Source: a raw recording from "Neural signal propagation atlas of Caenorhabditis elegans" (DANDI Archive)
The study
The authors activate head neurons of C. elegans one at a time with light while imaging calcium across the head, to ask how activity passes between neurons and how this compares with the anatomical wiring.

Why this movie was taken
It is a 59 s excerpt of one of many such recordings, not chosen for what it shows. The animal is an immobilized but awake L4 larva, wild-type background (AML462), with nuclear GCaMP6s (brighter = more calcium) and the light-activated actuator GUR-3/PRDX-2 throughout its neurons. Small spots are neuronal nuclei. Left: fluorescence. Right: change from the first 8 s, orange up, blue down. Two-photon pulses: 7.5-8.0 s aimed at neuron AWAL (ring 62% from left, 54% from top of each panel); 40.3-40.8 s at an unidentified neuron (34%, 28%). The ring marks the aim from 3 s before a pulse and is red during it; it can still be on screen afterwards. Each frame is a maximum projection of about 25 planes, 2 volumes/s, so depth is lost. The right panel averages each frame with the previous one. Motion and bleaching are uncorrected: movement gives paired orange and blue edges, and a flash only during a pulse may be laser artefact. Scale not recorded.

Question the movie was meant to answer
Does calcium change in the targeted neuron or in other neurons after each pulse, and if so where, when and in which direction?

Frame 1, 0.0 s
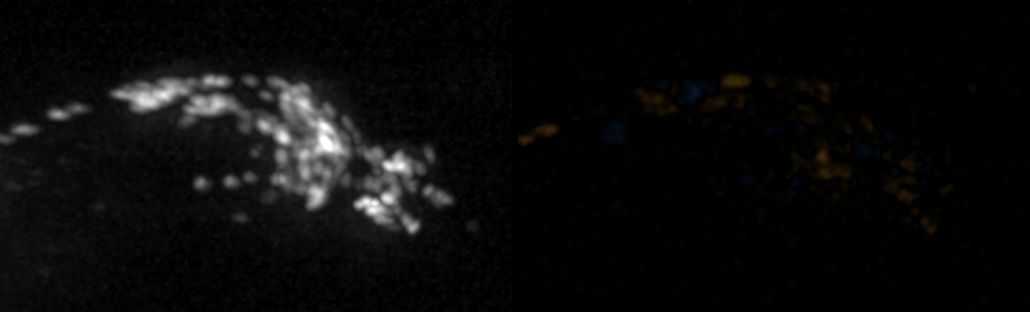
This is the head nervous system of a living, immobilized L4 worm, with each spot a neuron's nucleus reporting calcium through GCaMP6s. The head probably points right: an anterior group of nuclei is separated by a darker gap, the likely site of the nerve ring, from the dense ganglia behind it. The file of nuclei trailing from the elongated posterior cluster is probably the ventral nerve cord, making that cluster the retrovesicular ganglion and the upper edge ventral.

These neurons signal through chemical synapses, gap junctions and diffusing neuropeptides. Depolarization admits calcium, which reaches the nucleus with some delay, so brightness is a slow, indirect readout of activity and also depends on GCaMP expression. Light acting through GUR-3/PRDX-2 should excite a chosen cell. The first target, AWAL, is an olfactory neuron known from other work to sense attractive odours such as diacetyl; the second, unidentified, lies in the posterior cluster.

No pulse has been delivered. Weak, scattered increases and decreases from the 8 s mean, among the central ganglia, posterior cluster and cord, fit modest spontaneous activity in an awake animal, though slight movement or bleaching could contribute. This is the background any evoked response must exceed.

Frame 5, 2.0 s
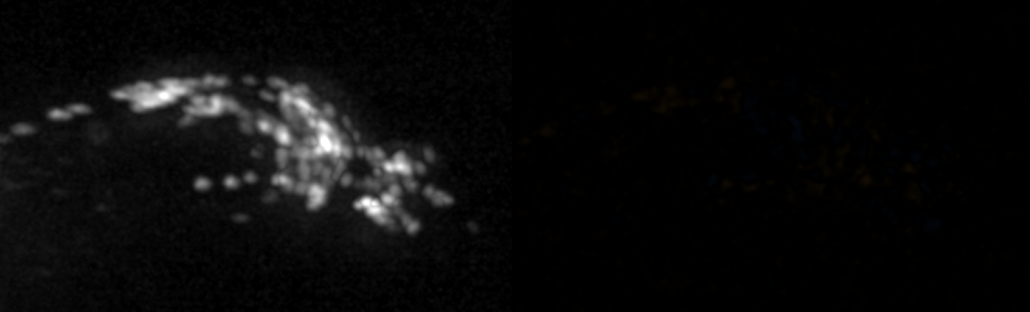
The head network stays near its resting state, with no sustained calcium rise or fall in any ganglion. Most departures from the 8 s mean, including the paired increases and decreases around the posterior cluster, fade almost together by 2 s, while the nuclei keep their arrangement and relative brightness. GCaMP6s takes seconds to dim after calcium falls, and nuclear calcium is slower still, so such rapid, widespread fading fits slight movement between volumes better than firing. The first note's reading of these differences as modest spontaneous activity therefore now looks weak.

One exception is a large, dim, round body just inside the presumed ventral cord, below its mean until 1.5 s and brightening by 2 s. It is about twice as wide as an isolated neuronal nucleus, so it is probably not a neuron but some other cell carrying the reporter. Its signal may have risen spontaneously, or it may have shifted into a sampled plane. Steady brightness does not mean silence: many C. elegans neurons are known to signal through graded potentials, and tonic activity would leave calcium level.

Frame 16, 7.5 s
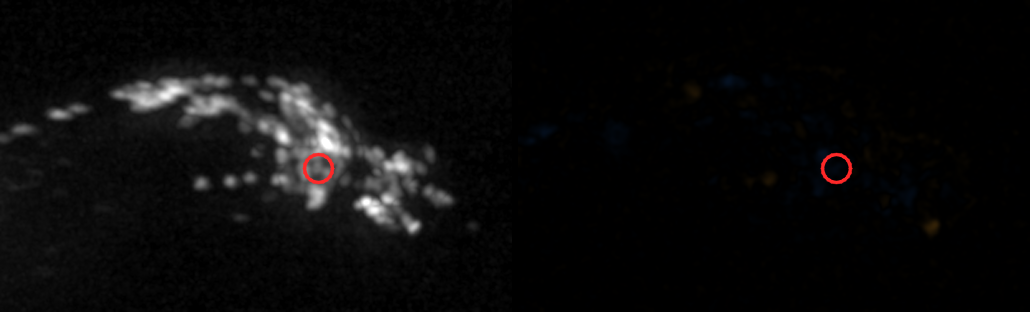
Light has only just begun to strike AWAL, and its nuclear calcium has not risen: the targeted region sits at or slightly below its 8 s mean. This does not yet test the response. GUR-3/PRDX-2 must first depolarize the cell, then calcium must enter, reach the nucleus and bind GCaMP6s, and the change map still includes the volume before the pulse.

The tissue is not entirely quiet beforehand. The large, dim, probably non-neuronal body inside the presumed ventral cord is above its mean at 3 s, fades over the next two seconds and is below it by 7.5 s. A quick rise and slower fade at a fixed place fit a small spontaneous calcium transient, though drift through the sampled planes remains possible. A nucleus at the front of the anterior group goes from below its mean at 4 s to above it at 6.5 s and brighter still at 7.5 s. Its rise began before the light, so AWAL cannot have started it. The short-lived, edge-like changes in the row of nuclei behind the central ganglia look more like movement.

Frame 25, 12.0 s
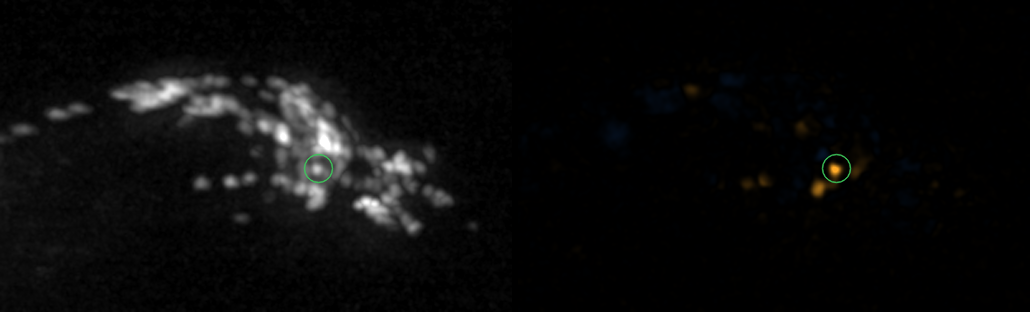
AWAL has responded to its light pulse: its nuclear calcium is still near baseline at 9 s, about a second after the light ends, then clearly above it at 10 s and still climbing at 12 s. A rise that grows in darkness cannot be laser flash, and its confinement to one nucleus argues against movement. The slow onset probably combines GUR-3/PRDX-2 signalling, calcium entry, spread into the nucleus and GCaMP6s binding.

A neuron just behind AWAL, on the side away from the presumed ventral cord, follows by about half a second: faint at 10 s, clear by 10.5 s and stronger at 12 s. AWAL may drive it through synapses or gap junctions, but stray excitation or coincident spontaneous activity could also explain it. A faint, elongated rise at the edge of the nerve ring, just in front of AWAL, is earlier still: it is present by 8.5 s, before AWAL's nucleus brightens. That order fits light reaching neighbouring tissue directly, or movement, better than drive from AWAL, unless nuclear calcium lags AWAL's true activation. A weaker rise at the rear of the central ganglia appears around 10 s. The row behind AWAL was already slightly raised at 7.5 s, so its activity is harder to attribute to the pulse. The anterior nucleus that rose beforehand has returned to baseline.

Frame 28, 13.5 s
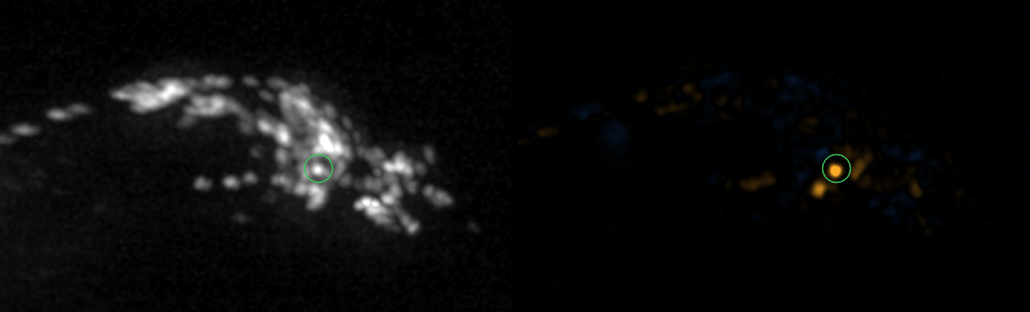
AWAL is still accumulating calcium more than five seconds after its light pulse ended: its nucleus brightens at each step from 12 to 13.5 s and now stands out clearly from its neighbours. A climb this long in darkness suggests that AWAL stays depolarized, probably because GUR-3/PRDX-2 signalling or its own calcium channels outlast the light, although slow entry of calcium into the nucleus would also stretch the rise.

The neuron just behind AWAL stays raised but has roughly levelled off, so it is not simply copying AWAL's signal through optical spill. That still does not separate synaptic drive from stray excitation. A fainter, fluctuating rise just in front of AWAL may be another responder. The weak central-ganglia rise noted earlier has mostly faded by 13 s, making it a poor candidate for a sustained response.

New scattered increases in the posterior cluster and cord appear together at 13.5 s, which fits slight movement better than spreading activity.

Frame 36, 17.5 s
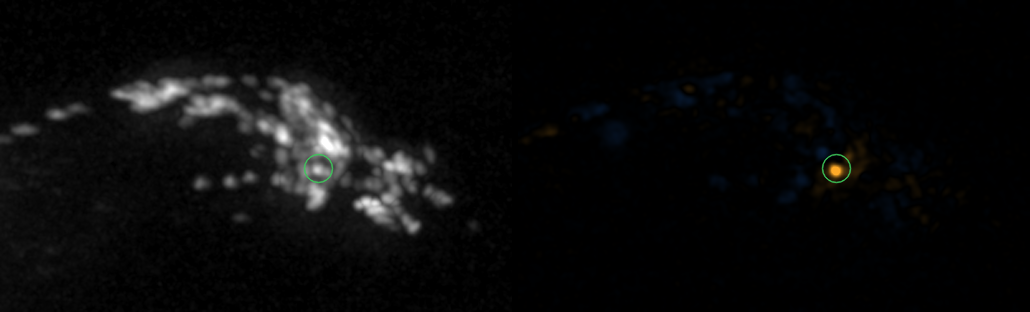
AWAL has stopped accumulating calcium but stays well above baseline almost ten seconds after its pulse, so the climb has given way to a long elevation. Its nucleus dims at 15-15.5 s, recovers by 16-17 s and dims again at 17.5 s. A drop within half a second is too fast for GCaMP6s to follow falling calcium, and distant nuclei change in the same volumes, so these dips reflect slight movement through the sampled planes rather than oscillation.

The neuron just behind AWAL behaves differently: its rise weakens from 14 s and is nearly gone by 17.5 s while AWAL remains high. If AWAL drives it, that drive must adapt, be depressed or be opposed by inhibition; a brief stray excitation would also fit. The faint rise at the nerve-ring edge in front of AWAL persists, but having begun before AWAL's own rise it is a weak candidate for a downstream response.

The large, dim, probably non-neuronal body inside the presumed ventral cord stays below its mean, but it was already low by 7.5 s, probably because its earlier elevation raised that mean, so this need not be inhibition by AWAL.

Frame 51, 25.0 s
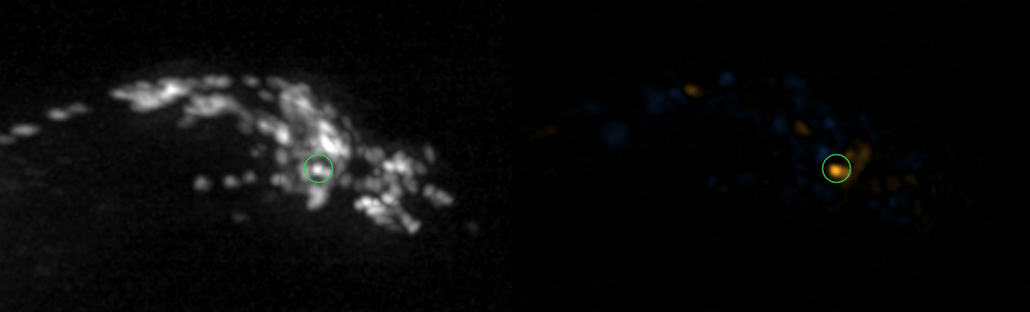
AWAL remains in a high-calcium state 17 s after its pulse ended, with its nucleus still the strongest elevation in the head at 25 s. Small dips and recoveries ride on it, shared with distant nuclei and so due to movement. Allowing for them, AWAL's fluorescence has begun to sag, from about two and a half times its baseline near 14 s to about twice by 25 s. Calcium entry therefore nearly, but not quite, balances extrusion, through lingering GUR-3/PRDX-2 signalling or AWAL's own channels, although slow nuclear clearance could contribute.

The neuron just behind AWAL has not risen again and has slipped below its own pre-pulse mean, so sustained calcium in AWAL does not bring a sustained response there. The diffuse rise in front of AWAL persists but fluctuates; it began before AWAL's nuclear rise, so it is not clearly downstream. A nucleus at the rear of the central ganglia is repeatedly above its mean from 21 s; it could be a weak response, but drift or spontaneous activity fits too.

A nucleus in the posterior cluster, at the second pulse's aim, is raised at 19, 21, 24 and 25 s but much less at 20 and 22.5 s. Such rapid reversals suggest movement, and make its baseline unsteady before it is stimulated.

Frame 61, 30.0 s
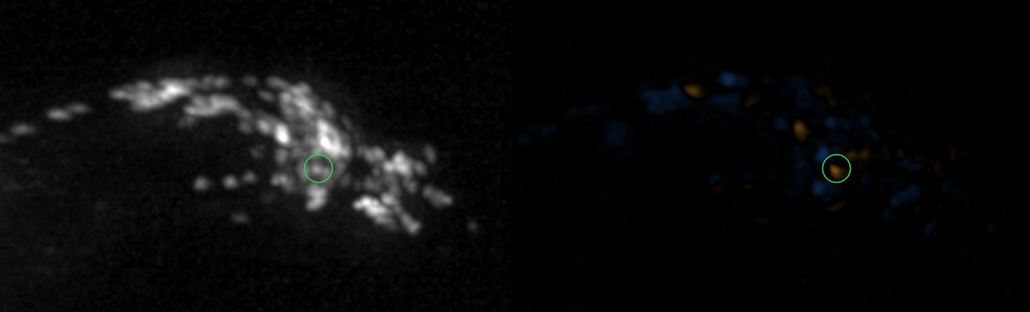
AWAL still holds elevated calcium 22 s after its pulse, but the elevation is slowly running down. Its nucleus dims at 26-26.5 s, is bright again by 27.5-28.5 s, then weakens to 30 s. These dips are largely movement, because distant nuclei change in the same volumes; beneath them the level has sagged since about 14 s, when it was some 150% above baseline, to about 90% above by 30 s. Gradual decline suggests that calcium entry is fading while pumps keep working.

A bright nucleus at the rear of the central ganglia stays above its mean throughout, and is strongest at 26.5 and 30 s, when AWAL looks weakest. This opposite pattern fits tissue moving in depth better than signalling, though a slow spontaneous or downstream rise could lie beneath it. The diffuse rise in front of AWAL fades by 30 s.

The posterior-cluster nucleus at the second pulse's aim also stays raised, though unevenly, so its baseline is already elevated before stimulation. Most decreases are small and probably bleaching or drift. Nuclei beside AWAL, on the cord side, are lower by a fifth to more than a third, a loss that began around the pulse. Inhibition is possible, but one distant nucleus has dimmed as much, so depth shift or bleaching cannot be excluded.

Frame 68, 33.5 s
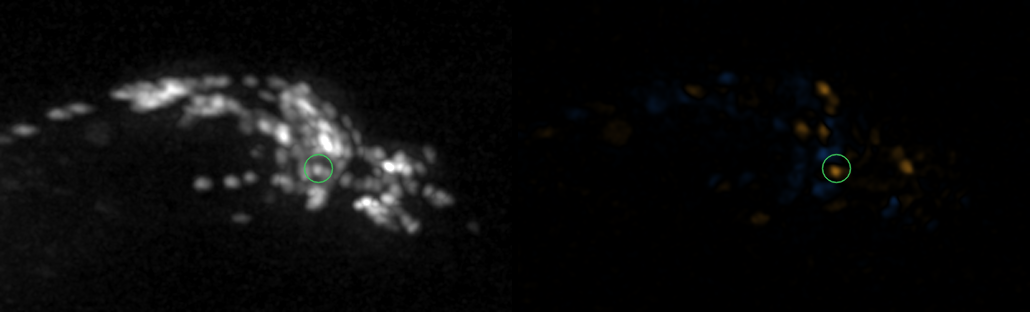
A group of scattered neurons is switching on together while AWAL's calcium declines. A nucleus near the ventral edge of the central ganglia is faintly up at 31.5-32 s and clearly raised by 33 s. A nucleus at the front of the central ganglia, distinct from the one at the rear that had flickered earlier, starts climbing at about 32.5-33 s, and an isolated nucleus on the presumed dorsal side and one in the anterior group are up by 33.5 s. Near-simultaneous, progressive rises in separated cells fit a spontaneous network event better than movement. They come about 24 s after AWAL's pulse, with no tight link to it.

AWAL recovers from its brief dip by 31 s, so that dip was movement, but its level then slides from about 90% above baseline to about 70% by 33.5 s. Its drive is fading while pumps remove calcium.

The large, dim body inside the presumed ventral cord appears within about a volume at 31.5-32 s, in the same place as before, and is weakening by 33.5 s. This may be a second spontaneous calcium transient in a probably non-neuronal cell, or a return into the sampled planes. The second target falls back toward its mean, so its raised baseline was not stable.

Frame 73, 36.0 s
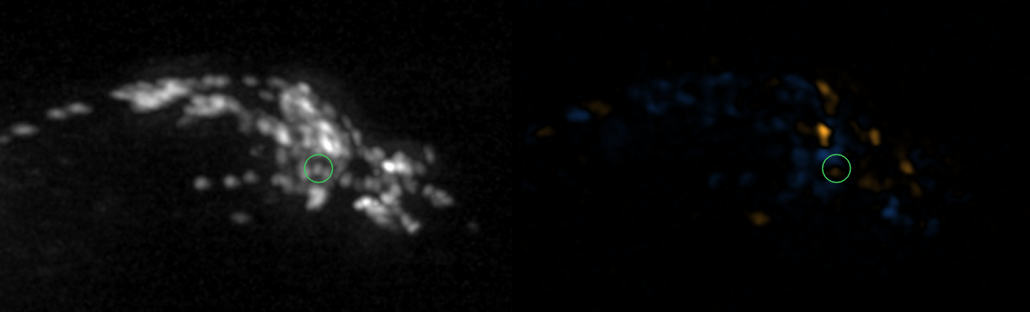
AWAL's elevated calcium is now running down faster, nearly 28 s after its pulse: allowing for movement, its nucleus goes from about 60% above baseline at 34 s to under 20% by 36 s. The slow sag before this and the steeper fall now fit real clearance, as GUR-3/PRDX-2 signalling or AWAL's own channels shut off and pumps remove calcium.

Over the same period the spontaneous-looking event grows. The nucleus at the front of the central ganglia climbs steadily, and the isolated dorsal nucleus and the anterior ones rise with it, while the one near the ventral edge stays raised. The front central nucleus is not the rear one that brightened during AWAL's earlier dips, and the rear one is itself weakening; the climb is smooth over seconds, not a jump between volumes. Tissue movement therefore does not readily explain it. AWAL's fall may belong to the same network change or merely coincide with it.

The large, dim body inside the presumed ventral cord fades by 34 s and is lost by 34.5 s. Much of the posterior cluster drifts slightly below its mean, probably through movement or bleaching, and the second target settles near its mean.

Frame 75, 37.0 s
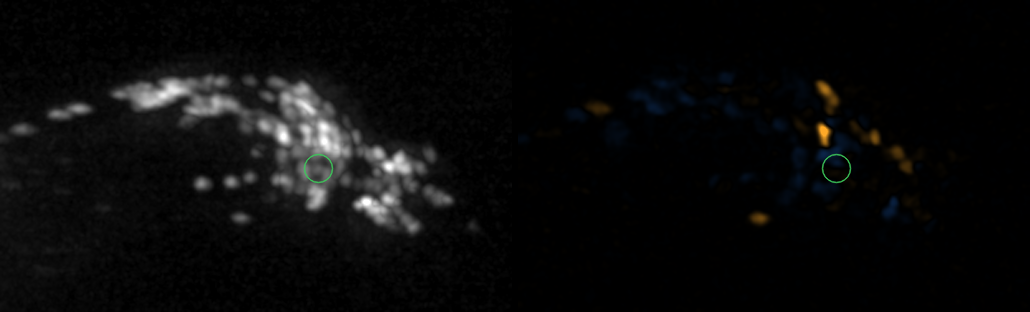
AWAL has lost its visible calcium elevation about 29 s after its pulse. A trace remains above its mean at 36-36.5 s, but at 37 s its nucleus is hard to distinguish from the surrounding tissue. The fall has been steep since 34 s, after a slower sag, and could reflect the end of GUR-3/PRDX-2 drive and removal of calcium by pumps. The last step, within half a second, is too abrupt for GCaMP6s and nuclear clearance alone, so a small shift in depth probably exaggerates it.

Meanwhile, a coordinated rise builds elsewhere. The nucleus at the front of the central ganglia and the isolated dorsal one strengthen again, several anterior nuclei are up, and a nucleus in the presumed ventral cord joins them at 36.5-37 s. Smooth growth over several seconds in separated cells, with the tissue almost still in plane, makes a shared network state more likely than movement. Other work describes long, opposed activity in groups such as the backward-command neurons AVA and the RME neurons (PMC13661047), but these cells are not identified. The rise is late for AWAL's pulse and precedes the second, so neither is a convincing cause.

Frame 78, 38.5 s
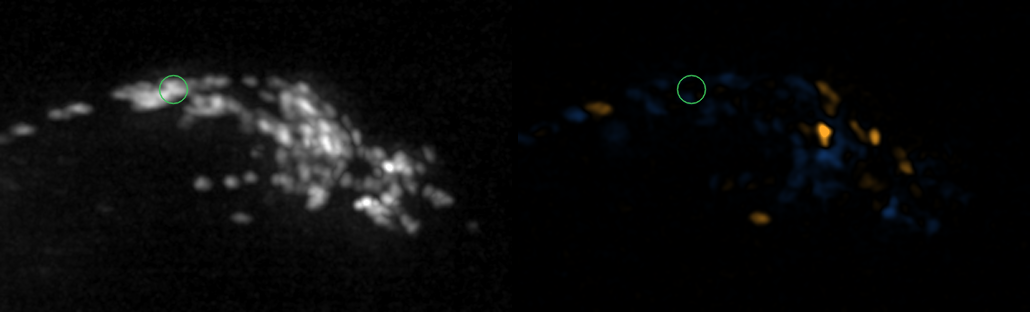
AWAL's calcium elevation stays lost for a further 1.5 s, 30 s after its pulse, and its nucleus now edges below its own pre-pulse mean. Earlier dips reversed within about a second, so this persistence, following a gradual decline, makes real recovery likely: GUR-3/PRDX-2 drive has ended and pumps have cleared the calcium. Tissue beside AWAL sinks further below its mean by 38 s. Inhibition accompanying the network change is possible; drift and bleaching are alternatives, and there is no new stimulus.

The coordinated rise continues. The nucleus at the front of the central ganglia keeps climbing, the isolated dorsal and cord nuclei stay high, and an anterior one strengthens. The nucleus near the ventral edge weakens between 37 and 38.5 s, so these cells do not all follow one shared time course.

The second target has not been stimulated. Its region is faintly raised at 37.5 s, then sits near its mean, a steadier baseline than before, though only over about a second.

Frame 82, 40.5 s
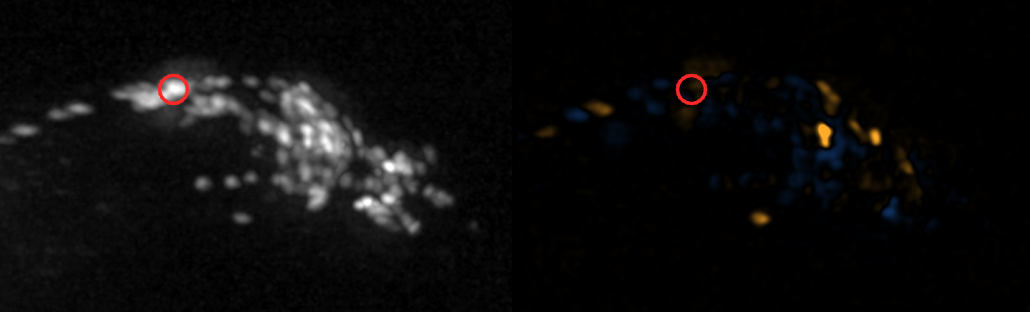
The second target is now being excited, but its sudden brightening cannot yet be read as a calcium response. Its nucleus stays near or slightly below its 8 s mean from 38.5 to 40 s, giving the test a steadier baseline than earlier, then flares at 40.5 s, during the pulse. A diffuse glow spreads at the same moment into tissue beyond the nuclei. This looks more like fluorescence or scattered light from the laser than calcium, because GUR-3/PRDX-2 signalling and nuclear calcium entry should need longer; AWAL's rise appeared only after its light ended. Real activation would show as elevation that outlasts the pulse.

AWAL's calcium shows no return and now lies below its own pre-pulse mean. The nucleus at the front of the central ganglia, the isolated dorsal one and an anterior one are still climbing, so this pulse did not start their elevation. A nucleus far back in the presumed ventral cord moves above its mean by 39 s, before the light, through spontaneous activity or movement.

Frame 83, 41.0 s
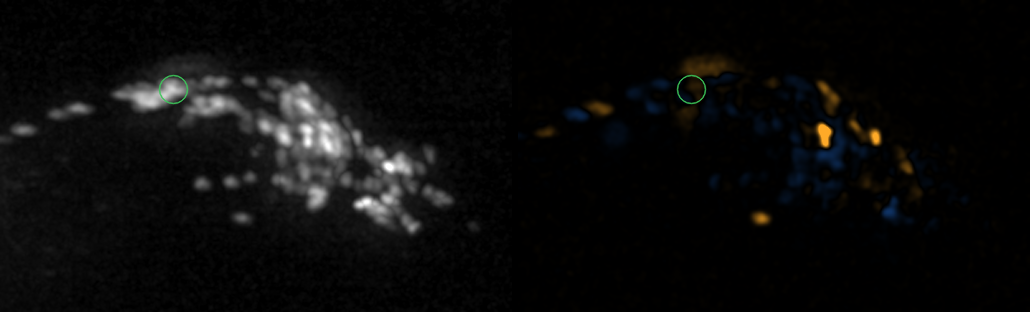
The second target shows no calcium response yet. Its nucleus flares at 40.5 s but is much dimmer by 41.0 s, just after the light ends. GCaMP6s in a nucleus takes longer than half a second to dim after calcium falls, so this rapid loss supports the earlier reading of the flare as light from the laser rather than activation. The diffuse glow outside the ventral edge is still present at 41.0 s, where no nuclei lie. It is probably scattered light or excited fluorescence from the last part of the pulse, caught in planes scanned for this volume, and the averaged change map prolongs it.

An absent rise is not a failure: AWAL needed over a second after its light ended, as GUR-3/PRDX-2 signalling and nuclear calcium entry took time. No other neuron changes clearly with the pulse. The bright central-ganglia and isolated dorsal nuclei remain raised as before it, and AWAL's elevation has not returned.

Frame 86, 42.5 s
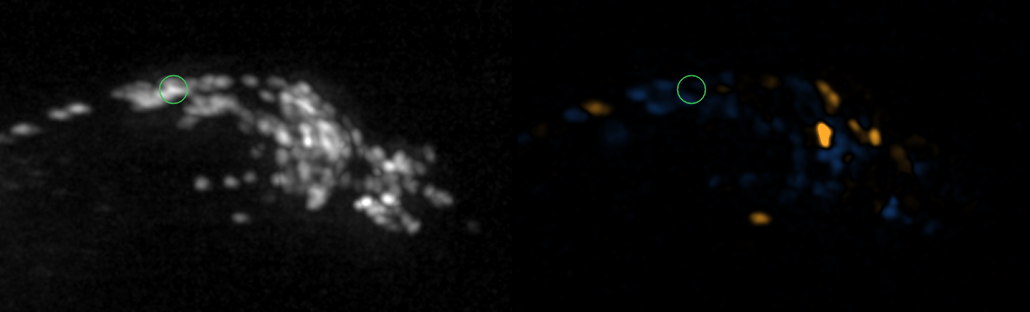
The second target still shows no calcium rise 1.7 s after its light ended: its nucleus sits at or slightly below its 8 s mean from 41.5 to 42.5 s. AWAL became clearly elevated between 1 and 2 s after its own pulse, so this cell is now reaching a comparable delay without a response. It may have been excited too weakly, express less GUR-3/PRDX-2, lie off the aim in depth, or simply respond more slowly. The glow outside the ventral edge shrinks by 41.5 s and is gone by 42.0 s, with nothing raised beneath it, which settles it as a laser effect.

Neurons around the target in the posterior cluster drift a little further below their means by 42.5 s. Inhibition is conceivable, but this cluster was already low before the pulse, so bleaching or movement is likelier. The coordinated elevation reaches its crest: the front central-ganglia and isolated dorsal nuclei are strongest at about 42 s, while some anterior ones begin to fade. AWAL sits clearly below its own pre-pulse mean.

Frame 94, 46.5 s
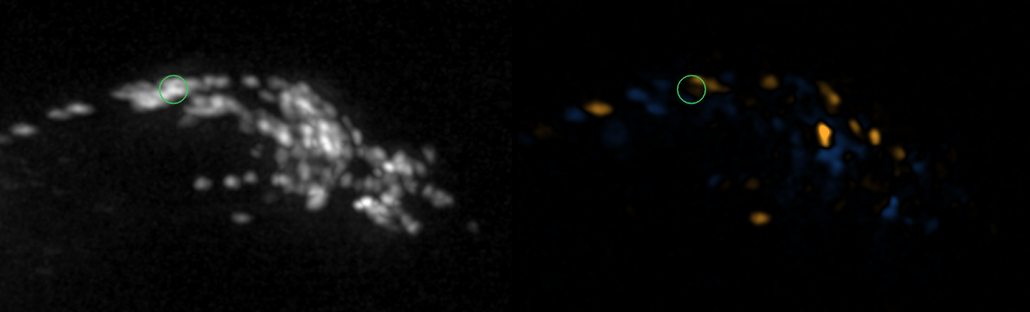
A possible late calcium rise is emerging beside the second target. A nucleus at the front edge of the targeted area, next to the aimed one, is near its mean at 44 s, rises above it by 45 s and stays up to 46.5 s, over four seconds after the light ended. Growth in darkness rules out laser flash. However, the onset is later than AWAL's and off-centre, and the aimed nucleus itself stays near its mean, so the active cell is probably a neighbour, reached by stray light, by coupling to the target, or active spontaneously. Unlike the aimed nucleus, whose signal wandered earlier, this neighbour had a quiet baseline, which makes its rise harder to dismiss as drift.

A nucleus between the target and the central ganglia, along the ventral edge, also brightens, but it was already faintly raised at 42.5 s. The front central-ganglia, anterior and cord nuclei remain high, while the isolated dorsal one has eased from its peak. AWAL is about a third below its own pre-pulse mean, more than the typical nucleus has lost. That decline preceded this pulse, so it is not inhibition evoked by it.

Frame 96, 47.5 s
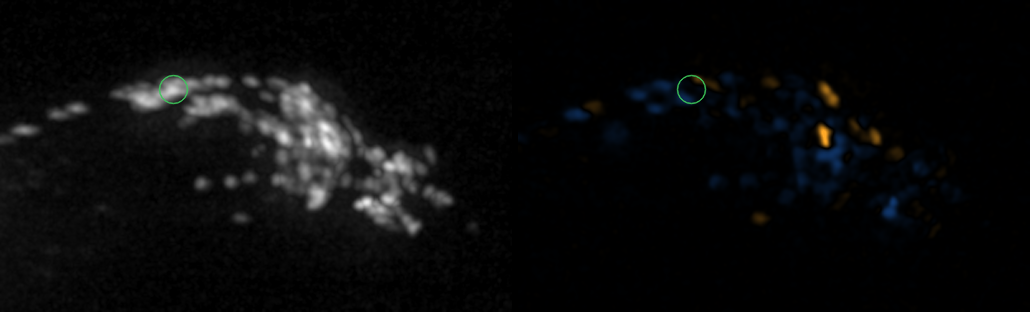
The late rise beside the second target dips, but so does most of the head. The nucleus at the front edge of the targeted area weakens from 46.5 to 47.5 s, leaving a thin trace above its mean, while the rear side of the target goes below it. Over the same second many distant nuclei dim together, among them the raised cord nucleus, the nucleus between target and central ganglia, and the isolated dorsal nucleus with the small row near it. Neurons this scattered are unlikely to clear calcium together by chance, so a shift through the sampled planes explains the dip, and it cannot be read as decay of a response.

The nucleus at the front of the central ganglia stays strongly raised but begins to fall, and the one near the ventral edge strengthens, so the dimming is not uniform bleaching. The coordinated elevation that crested near 42 s may be starting to wane. AWAL stays below its own pre-pulse mean. The spreading faint decreases do not show evoked inhibition.

